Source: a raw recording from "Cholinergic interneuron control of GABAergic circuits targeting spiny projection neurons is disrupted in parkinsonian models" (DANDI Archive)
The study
Cholinergic interneurons release acetylcholine, which acts on GABAergic interneurons that regulate spiny projection neurons. The authors compare this circuit in healthy mice and Parkinson's disease models. The sensor collection measures electrically evoked acetylcholine release in control and model slices, with repeated trials per field.

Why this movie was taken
It is one trial of many (model mouse 2, slice 2, field 3, trial 2), not chosen for what it shows. Male C57BL/6 mouse; keywords say dopamine depletion, but the exact model is not given; the session code appears to indicate no drug. 280 µm sagittal live slice, two-photon imaging at 920 nm of GRAB-ACh3.0, a membrane sensor that brightens on binding extracellular acetylcholine. Left: fluorescence, fixed contrast. Right: dF/F against the 3 s before the pulse, -20% (black) to +150% (white). Disc 50 µm across; black corners and central dot are unscanned. 176 frames, 0 to 8.991 s, about 51 ms apart. One electrical pulse is logged at 4.95 s, from a bipolar electrode outside the field. Three-frame smoothing slightly blurs onset; spatial smoothing hides fine detail in dF/F. Motion and bleaching are uncorrected; flicker is photon noise; orientation may be rotated or mirrored.

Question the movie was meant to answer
Does sensor fluorescence change around the pulse in this field, and if so when, where, by how much and for how long?

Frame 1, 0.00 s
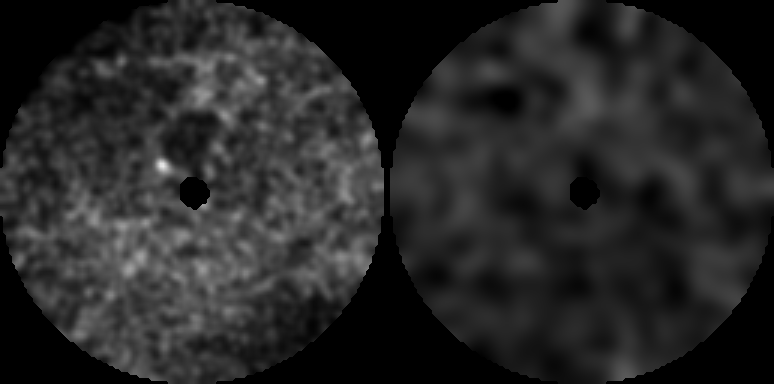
This patch of striatal neuropil is at rest, nearly five seconds before the pulse. Cholinergic interneurons are only a percent or two of striatal neurons, but their dense axons fill the tissue with release sites. In slices they often fire spontaneously, and acetylcholinesterase quickly breaks down what they release. Acetylcholine excites some GABAergic interneurons through nicotinic receptors, and these in turn inhibit spiny projection neurons. Dopamine normally restrains the cholinergic cells, partly through D2 receptors, so its loss could alter release.

GRAB-ACh3.0, built on a muscarinic receptor, sits in the membranes of expressing cells and reports acetylcholine reaching them. Its fine, mottled fluorescence fits interwoven dendrites and axons. The rounded gap above the unscanned centre, about 7 µm across, is probably an unlabelled cell body or a vessel in cross-section; the bright speck beside it may be autofluorescence or clumped sensor. The dimmer areas near the edges probably contain less sensor membrane.

The dF/F is near zero with weak patches, best explained by photon noise, so there is no evident release event. Resting brightness mixes sensor abundance with bound transmitter, so it cannot give the tonic acetylcholine level. The pulse will test how much acetylcholine these axons can release together, and how long it lasts.

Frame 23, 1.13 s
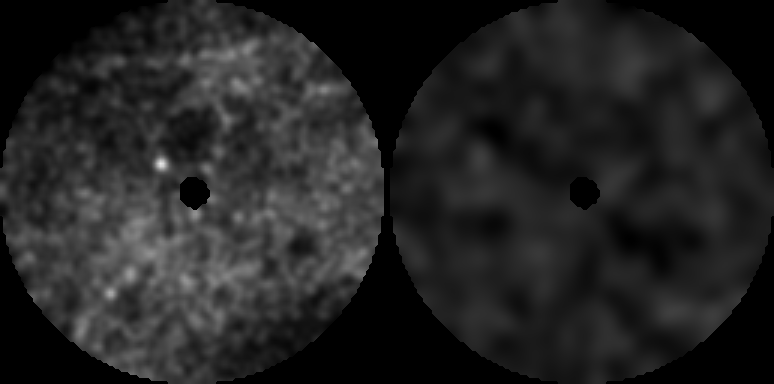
The neuropil stays at rest: no acetylcholine transient rises above the noise during this first second. Weak dF/F patches appear and vanish at different places from one moment to the next. A real release event large enough to detect should brighten one region and fade over several frames, because GRAB-ACh3.0 releases its ligand fairly slowly.

This does not mean the cholinergic axons are silent. If they are firing, scattered and unsynchronised release that acetylcholinesterase clears quickly could hold a steady level with no visible peaks, and small local events would be lost in the noise and smoothing. What the quiet field argues against is a large, synchronous spontaneous discharge.

The tissue is also holding still: the rounded gap and its bright speck keep their places, and a smaller gap, about 3 µm across, recurs on the opposite side of the unscanned centre, probably an unlabelled process or small vessel. The field-average dF/F settles from about 5% to 1-2% in the first 0.4 s and then stays near 1%. A smooth loss shared by the whole field is more likely early bleaching as scanning starts than a fall in tonic acetylcholine.

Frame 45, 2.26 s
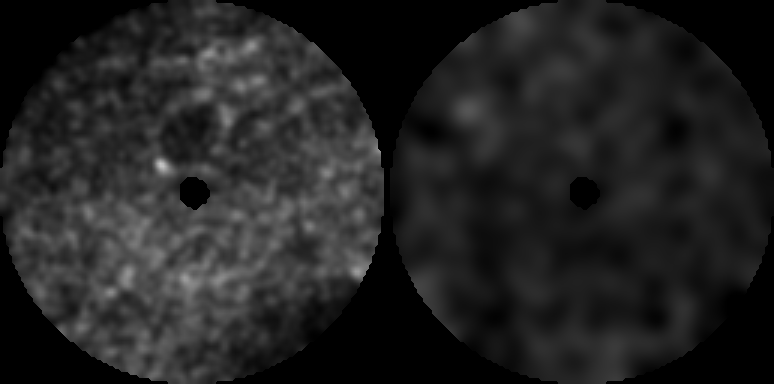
The neuropil is still at rest, with no acetylcholine transient that stands out from the flicker. The brightest dF/F patch now lies in the dimmer tissue beyond the bright speck. A weak patch about 0.2 s earlier was roughly 3 µm away, so the two do not form one site that brightens and decays. Where there is less sensor membrane, few photons make the ratio noisier, which is the likelier explanation. A very small local release cannot be excluded.

The cholinergic axons therefore show no sign of a spontaneous synchronous discharge before the pulse. Near-zero dF/F now says less about slow drift, because the tissue entered the reference period at 1.95 s. Since 0.4 s the field average has slid by only about one percent, too slowly and evenly for a release event and most simply explained by bleaching.

The large gap persists, with sensor-bearing neuropil around it, so this is still the same patch of tissue.

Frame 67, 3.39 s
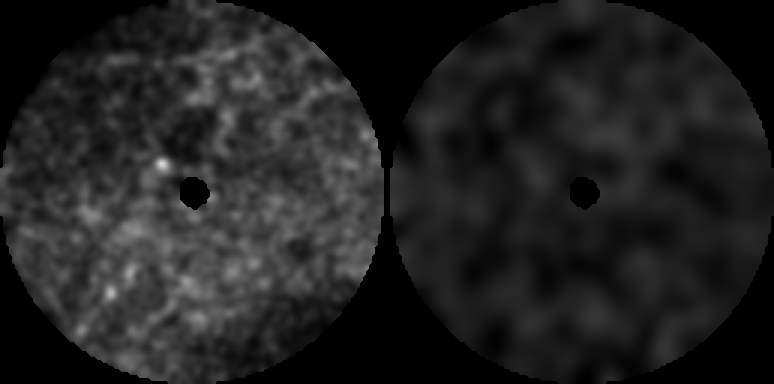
The neuropil remains at rest, and the frames show no synchronous acetylcholine release. The weak dF/F patch seen at 2.26 s in the dimmer tissue had gone by 2.47 s. In other recordings from this study evoked GRAB-ACh3.0 signals fade with time constants of about 0.2-0.3 s, so a real release event should probably have left a fading trace there. This strengthens the photon-noise reading, and the later faint patches are equally brief and scattered.

Some fine structure does hold its place. A thin line crosses the tissue beyond the large gap, probably a sensor-bearing dendrite or axon bundle. A small bright spot on the opposite side of the unscanned centre has recurred since the first second. With no lasting dF/F rise there, it is more likely sensor-rich membrane or autofluorescence than an active release site.

The cholinergic axons may still be releasing acetylcholine tonically, since a steady level would be absorbed into the baseline.

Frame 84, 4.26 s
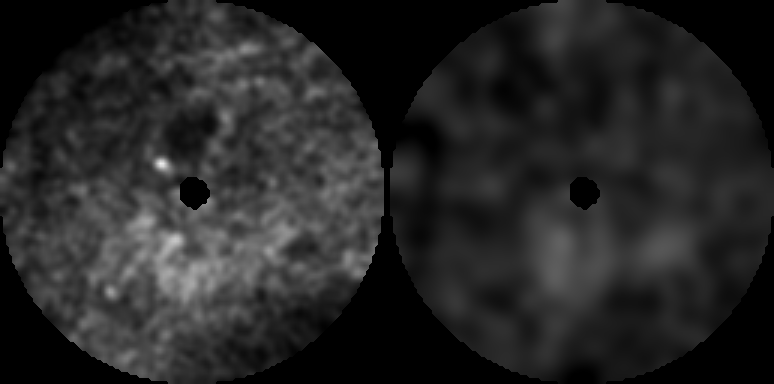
A cluster of cholinergic release sites has probably just discharged spontaneously, about 0.7 s before the pulse. The neuropil was quiet through 4.11 s, with only scattered flicker. By 4.26 s GRAB-ACh3.0 has brightened in a patch roughly 10 µm across on the side of the unscanned centre away from the large gap, with a weaker patch beside it near the small gap. The rise, very roughly 30-40%, is larger and broader than the earlier flicker and also shows in the raw fluorescence.

The large gap and bright speck hold their places, so a sideways shift is unlikely, though a brief focus change is not excluded. One axon's branches, or a few neighbouring axons firing together, could raise acetylcholine locally while acetylcholinesterase limits its spread; the sensor cannot tell these apart. A fading trace over the next frames would support release. If it persists, the sensor may not be back at rest when the pulse arrives.

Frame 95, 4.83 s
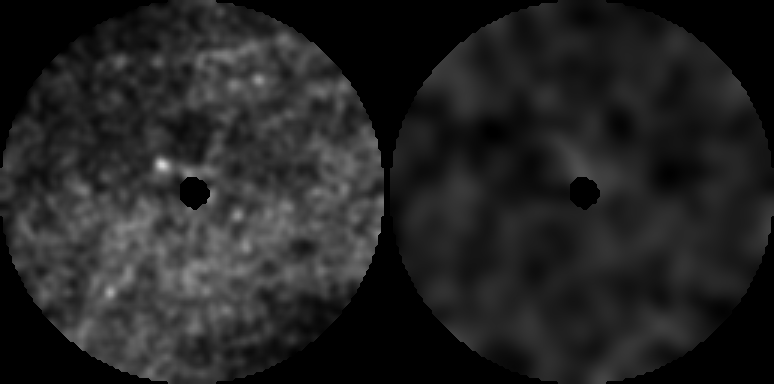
The spontaneous acetylcholine event spreads, peaks and has mostly faded before the pulse. By 4.37 s the GRAB-ACh3.0 rise has widened from the first patches into a continuous band roughly 25-30 µm long, strongest toward the small gap and averaging about 35% above its level before the event. It is weaker and more even by 4.47 s, under half its peak by 4.62 s, and hard to see against the flicker by 4.73 s. This fast rise and smooth decay, with a time constant near 0.26 s and both gaps in place, strengthens the release reading and makes a focus change less likely.

The widening could reflect more release sites joining in or acetylcholine diffusing outward; frame smoothing hides their order. The fade probably combines breakdown by acetylcholinesterase with transmitter leaving the sensor. The weak patch now beside the unscanned centre is no larger than flicker.

The band has not fully recovered: averaged over its area, about a fifth of the peak remains 0.12 s before the pulse. The map hides this because its reference period includes the event itself. The axons may also be partly depleted or restrained by muscarinic autoreceptors, which this sensor cannot show.

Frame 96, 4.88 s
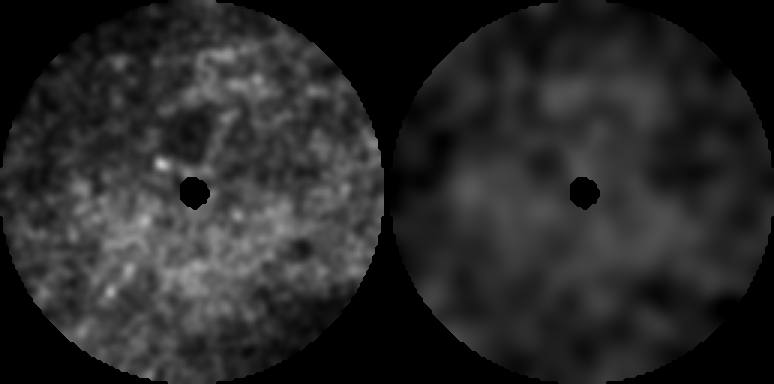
The cholinergic axons have probably just begun releasing acetylcholine in response to the pulse, although this frame is labelled about 0.07 s before it. At 4.83 s most of the neuropil was near baseline. Now GRAB-ACh3.0 is up by very roughly 15-20% in the central neuropil on both sides of the unscanned centre, falling to almost nothing at the rim, and the raw fluorescence brightens too. Three-frame smoothing draws in the next frame, whose scan probably spans the pulse, so an evoked rise would appear early and diluted. A second spontaneous discharge is possible but would be a coincidence.

Unlike the event at 4.26 s, which began in local patches, this rise surrounds the centre from the start, as expected if the electrode recruits many axons at once. The weaker rim may reflect scan order rather than less release. The bright speck shows little rise, which favours autofluorescence or unresponsive clumped sensor. A steep further rise would support evoked release.

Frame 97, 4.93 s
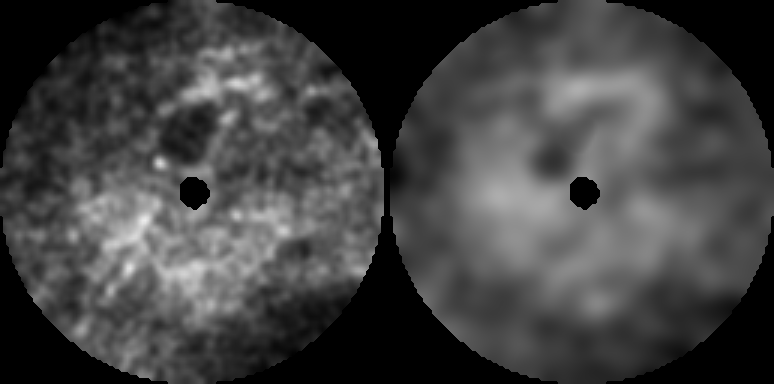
The cholinergic axons are now releasing acetylcholine together across the field, and the steep further rise strongly favours evoked release over a second spontaneous discharge. GRAB-ACh3.0 has climbed within one frame from roughly 15-20% to about 50-70% over much of the central neuropil, already above the earlier spontaneous event. The logged pulse falls about 0.02 s after this label; because smoothing mixes in neighbouring frames, this is still a diluted view of the onset.

The response is broad but uneven, strongest beside the unscanned centre and in an arc beyond the large gap. Local release-site density or acetylcholine clearance could cause this, although photon noise also contributes. The rim has begun to rise but lags, consistent with scan order or weaker release there.

The darkest spot in the central dF/F lies over the bright speck, strengthening the autofluorescence or unresponsive-sensor reading. The large gap stands out more clearly as the surrounding sensor-bearing membranes brighten, with no obvious tissue shift.

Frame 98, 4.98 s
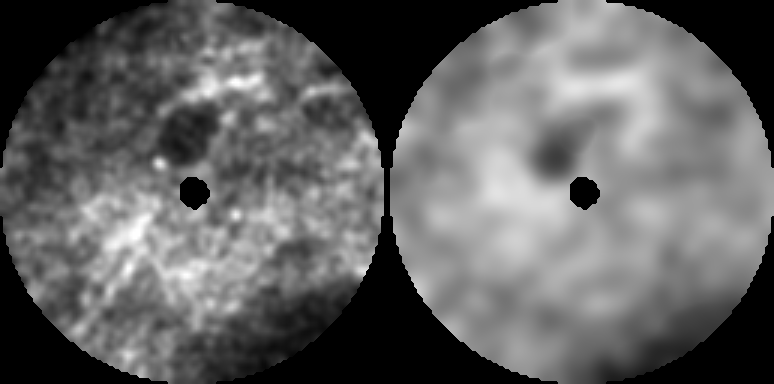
The cholinergic axons have now driven acetylcholine up across nearly the whole field, and GRAB-ACh3.0 is still climbing just after the pulse. Much of the neuropil reaches roughly 70-100%, with peaks near 120% beside the unscanned centre and in the arc beyond the large gap. Where the spontaneous event occurred, the evoked signal is about two and a half times as large. The leading areas already led at 4.93 s, so they may reflect differences in release-site density, clearance or responsive sensor, though their earlier lead also follows scan order.

Most of the rim has nearly caught up within one frame, which favours scan order over weaker release as the cause of its lag. The exception is the dimmest edge, beyond the small gap, where the mapped rise stays near 10-20%. It may be a myelinated fibre bundle with few cholinergic terminals and little sensor, but background light shrinks its ratio and the map deliberately damps dim tissue, so weak release cannot be concluded.

The bright speck still barely responds. Frame smoothing means the climb cannot be read as acetylcholine release still continuing; sensor binding also takes time.

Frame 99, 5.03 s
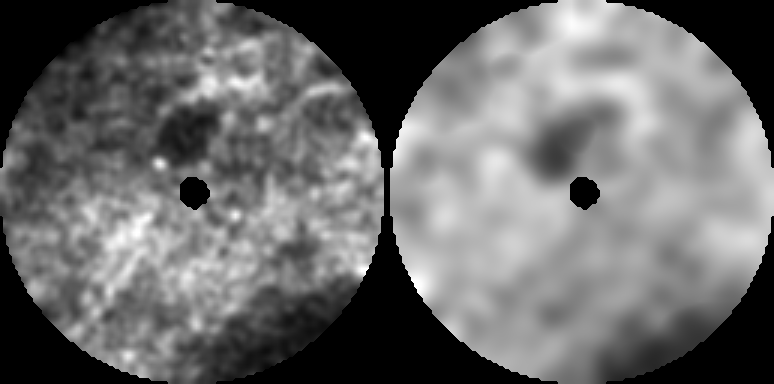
The acetylcholine response is reaching its crest about 0.08 s after the pulse: GRAB-ACh3.0 has nearly stopped climbing in the central neuropil, at roughly 80-110%, while the rim continues up to join it. Release by the recruited axons is probably already over, since a single pulse normally evokes a brief discharge. Sensor binding and frame smoothing can carry the signal to this point, and acetylcholinesterase should now be gaining on the transmitter.

The tissue beside the unscanned centre no longer leads and has slipped slightly, so my reading of lasting local differences is weaker there. The arc beyond the large gap still stands out somewhat. The brightest spots, near 150% at the outer rim, may be edge noise.

The low-response zone now extends from the bright speck over the large gap, as expected where there is little sensor membrane. The dim edge beyond the small gap also stays low, so its weak response was not just a scanning delay.

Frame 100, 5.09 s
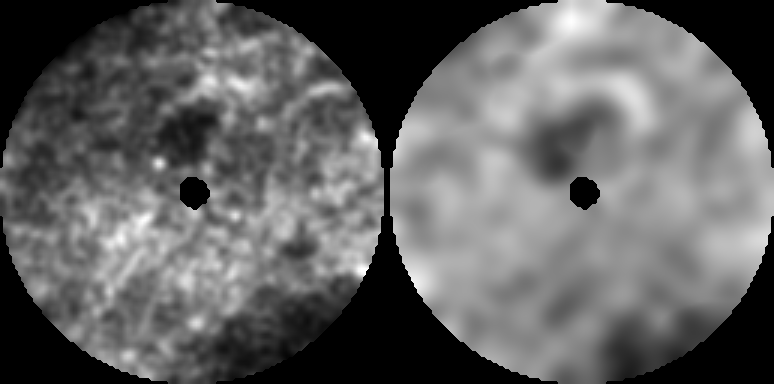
Acetylcholine clearance now outweighs release, and the response has passed its crest about 0.14 s after the pulse. GRAB-ACh3.0 has slipped from roughly 90% to about 80% across much of the neuropil, most clearly between the unscanned centre and the nearby rim. This early fall is shared across the tissue and much slower than the rise. Acetylcholinesterase is probably removing the free transmitter while ligand leaves the sensor, and the trace cannot separate the two. Nicotinic receptors on GABAergic interneurons close to release sites probably saw a briefer pulse than this trace suggests.

The brightest stretch of the arc beyond the large gap holds near 120% while its surroundings fade, which supports a lasting local difference: more release, slower clearance or more responsive membrane. The bright band is also plain in the raw fluorescence, and the tissue has moved by no more than about 0.2 µm, too little to create the arc. The dim edge beyond the small gap remains low.

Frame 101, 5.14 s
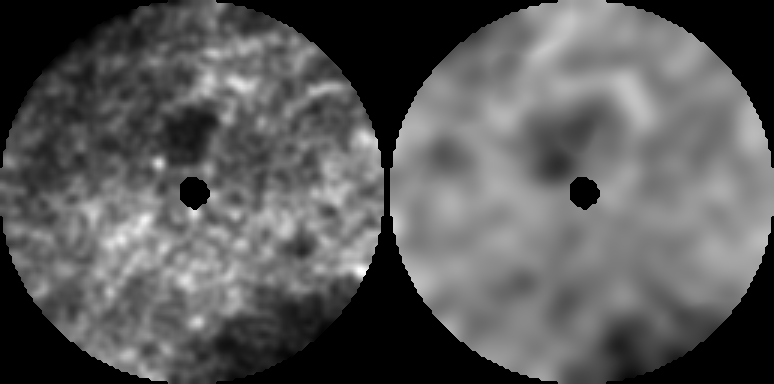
Acetylcholine clearance keeps outpacing release: about 0.19 s after the pulse, GRAB-ACh3.0 has slipped from roughly 80% to about 70% across much of the neuropil, and the raw fluorescence dims with it. The fall is shared by regions on both sides of the unscanned centre, as expected when acetylcholinesterase clears transmitter throughout the tissue and the sensor releases its ligand. There is no sign of a second, rebound discharge.

The arc beyond the large gap is now fading too, to roughly 85-100%, but still stands above its surroundings. That fits a larger local response decaying alongside the rest, and weakens the idea of slower clearance there.

A low patch about 4-5 µm across, near 40%, has deepened in the dimmer tissue beyond the bright speck. Because it was much fainter one frame earlier and that tissue yields few photons, noise is likelier than a pocket of fast clearance; persistence would change that reading. The speck and the dim edge beyond the small gap remain low.

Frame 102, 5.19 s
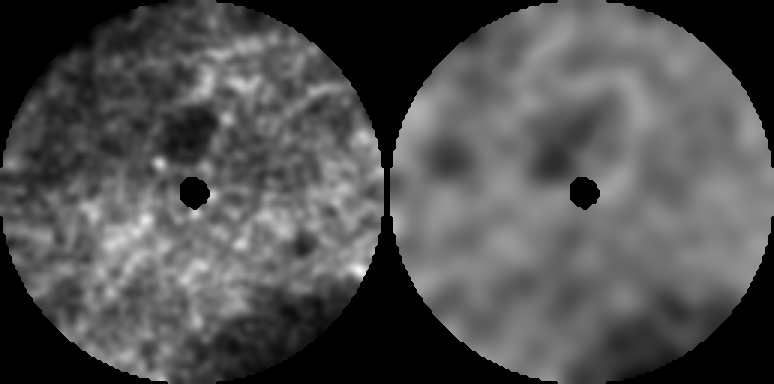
Acetylcholine continues to clear with no second wave of release. About 0.24 s after the pulse, GRAB-ACh3.0 has eased from roughly 70% to 60% across most of the neuropil. The loss since the crest, a little over a third in 0.16 s, is not clearly slower than the fade of the much smaller spontaneous event. That gives no hint that acetylcholinesterase was overwhelmed by the larger release. One step may limit both fades, but the trace does not say whether it is enzymatic clearance, diffusion or ligand leaving the sensor.

The arc beyond the large gap has dropped faster than its surroundings, to roughly 70-75%, and now barely stands out. This further weakens slow clearance there; some of its earlier height was probably noise.

The low patch beyond the bright speck has persisted and deepened to about 20-25%. Smoothing makes neighbouring frames share data, so this is not yet independent support for a real pocket of low acetylcholine. The bright speck and large gap have not moved, which argues against a sideways shift as the cause.

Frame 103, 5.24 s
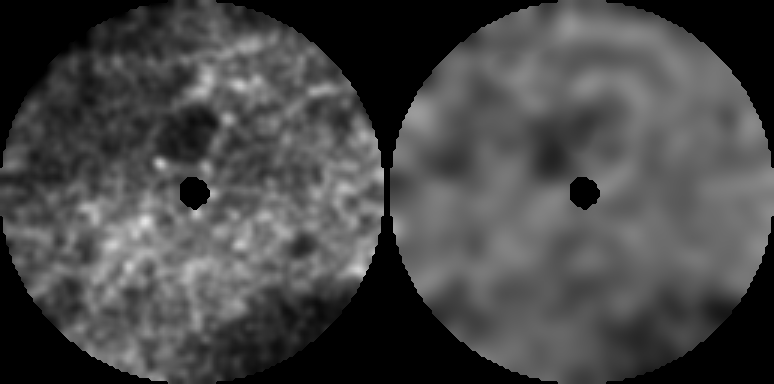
Acetylcholine clearance continues at a steady pace, and about 0.29 s after the pulse the response has lost roughly half its height. GRAB-ACh3.0 has eased from about 60% to 45-50% across most of the neuropil, roughly 0.2 s after the crest, yet remains above the average peak of the spontaneous event. With no plateau or second rise, the trace fits one brief discharge followed by acetylcholinesterase action and ligand leaving the sensor, rather than continuing release.

The arc beyond the large gap has almost merged with its surroundings, near 60%. Similar faint curved bands now appear farther out, so some of that pattern may come from noise along a curved scan path rather than from axon arrangement.

The low patch beyond the bright speck stays near 20% but is less sharply defined as the surrounding tissue falls toward it. That gives little support for a pocket of fast clearance. The bright speck and dim edge remain the weakest responders.

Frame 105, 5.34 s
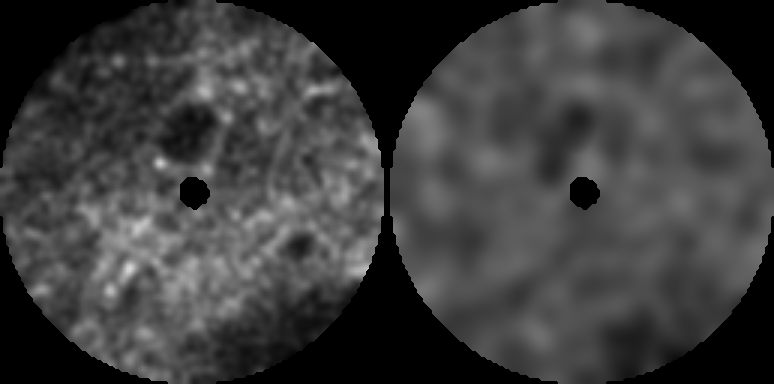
Acetylcholine clearance continues across the whole field. About 0.39 s after the pulse, GRAB-ACh3.0 has fallen from roughly 45-50% through about 40% to near 33% in most of the neuropil, around the peak height of the earlier spontaneous event. About a third of the crest remains after 0.3 s, so the fall fits a single exponential with a time constant near 0.3 s. That suits one brief release, removed by acetylcholinesterase and diffusion while ligand leaves the sensor; there is no sign of renewed discharge.

The curved bands, including the arc beyond the large gap, have broken up into ordinary mottling, so any local advantage there has faded. The low patch beyond the bright speck has also merged with its surroundings, which favours noise over a pocket of fast clearance.

The low-response zone now resolves into two spots, over the speck and over the large gap, as expected if neither contains much responsive sensor membrane.

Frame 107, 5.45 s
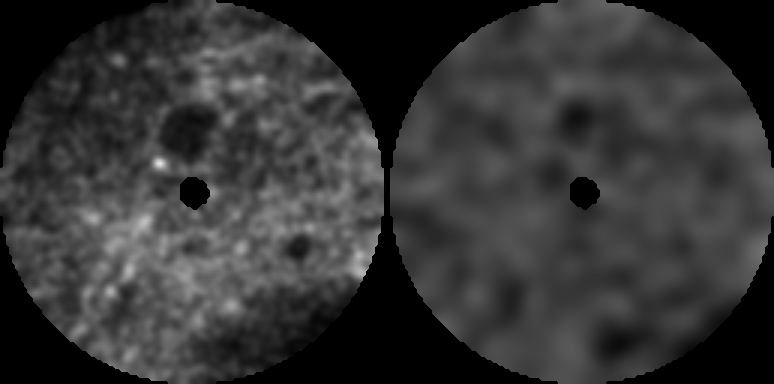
The acetylcholine signal keeps draining away, and about 0.5 s after the pulse roughly a quarter of the crest remains. GRAB-ACh3.0 has eased from near 33% to about 23% across most of the neuropil, now below the spontaneous event's peak, and the raw fluorescence dims with it. That is close to what a time constant near 0.3 s predicts, so the field shows neither a slow second phase nor renewed discharge. Acetylcholinesterase has probably removed much of the evoked transmitter by now; how much of the remaining signal is free acetylcholine and how much is ligand still on the sensor cannot be told from this trace.

The decay is shared by tissue on both sides of the unscanned centre; new weak patches toward the rim are no larger than flicker. The speck differs less from its surroundings as they fall toward it, as expected if it never responded much. The large gap and the dim edge beyond the small gap average only about 5-10%; so little sensor is present there that this cannot be read as lower acetylcholine.

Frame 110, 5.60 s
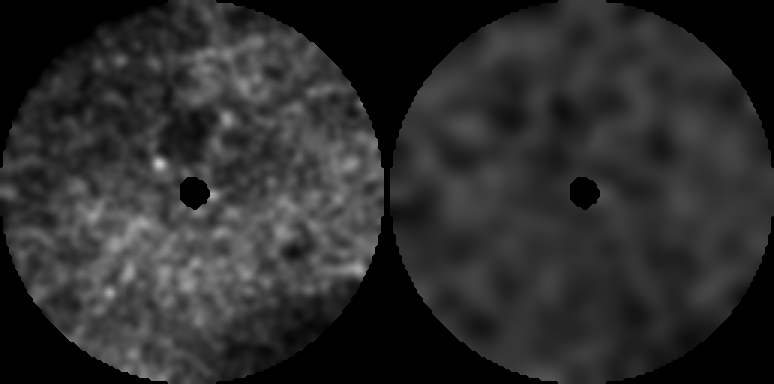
The evoked acetylcholine signal is now down to its tail, with about a sixth of the crest left 0.65 s after the pulse. GRAB-ACh3.0 has slipped smoothly from about 23% through 18% to near 12-15% across most of the neuropil, still on course for a time constant near 0.3 s. From about 35%, this response took roughly a quarter of a second to become faint, much as the spontaneous event did. That argues against overloaded acetylcholinesterase, without showing whether clearance or sensor unbinding sets the pace.

The large gap, the speck and the dim edge beyond the small gap stand out less in dF/F because the responsive tissue around them is falling toward their level. New low patches beyond the speck shift between frames in photon-poor tissue, so they are probably noise. Both gaps also look less crisp in the raw fluorescence, as expected when surrounding membranes dim, though a slight focus change is possible. No renewed discharge appears.

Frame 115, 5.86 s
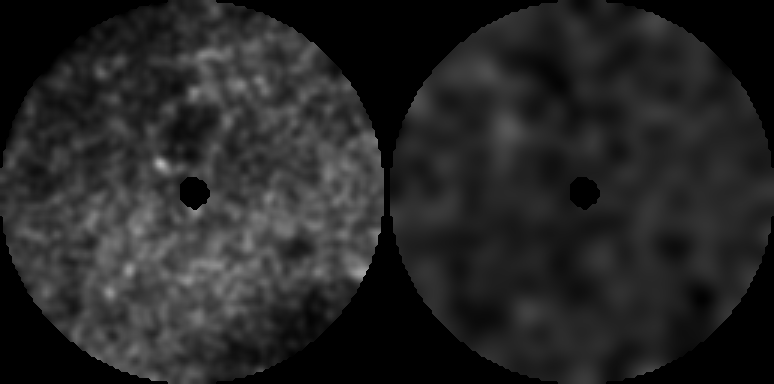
The striatal neuropil has almost cleared the evoked acetylcholine: about 0.9 s after the pulse, GRAB-ACh3.0 has eased from near 12-15% to roughly 5% across most of the field. That is still close to a time constant near 0.3 s, so one brief release followed by acetylcholinesterase action and sensor unbinding explains the whole fall, with no slow tail or rebound discharge.

A weak patch about 3 µm across appears in the dimmer tissue beyond the speck by 5.81 s and remains at 5.86 s, near 30%. It is much smaller than the spontaneous event at 4.26 s. The raw fluorescence brightens there too, but both views come from the same few photons, and frame smoothing alone would stretch a one- or two-frame fluctuation this long. It is probably noise; a fading trace over several more frames would suggest local release.

The large gap regained a crisp outline by 5.70 s, making the focus change I raised at 5.60 s less likely. In other work cholinergic interneurons often pause after strong activation, but the field shows no general dip below baseline so far.

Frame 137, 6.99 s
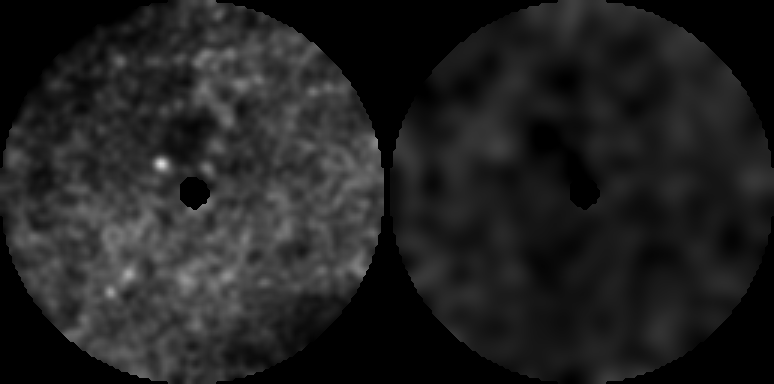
The evoked acetylcholine response is over, and the neuropil has settled back to rest by about 2 s after the pulse. GRAB-ACh3.0 loses its last few percent by roughly 6.1-6.4 s, then stays near baseline with only scattered flicker. The axons show no rebound discharge or second spontaneous event, and no slow tail suggests lingering acetylcholine.

The weak patch beyond the speck was gone by 6.06 s, which favours noise over local release. The field now averages about 2% below the reference, but it read much the same just before the spontaneous event, at 3.6-4.1 s. This is therefore not an undershoot: the reference period was lifted by that event, and fluorescence was already sliding slowly, probably through bleaching. No pause in tonic release needs to be invoked. The deeper low patch beside the large gap appears only in this last view, where photons are few, so it is no evidence for a pause. The gap has softened since 6.06 s while the speck looks sharper, so a small focus drift could also contribute to that local change.

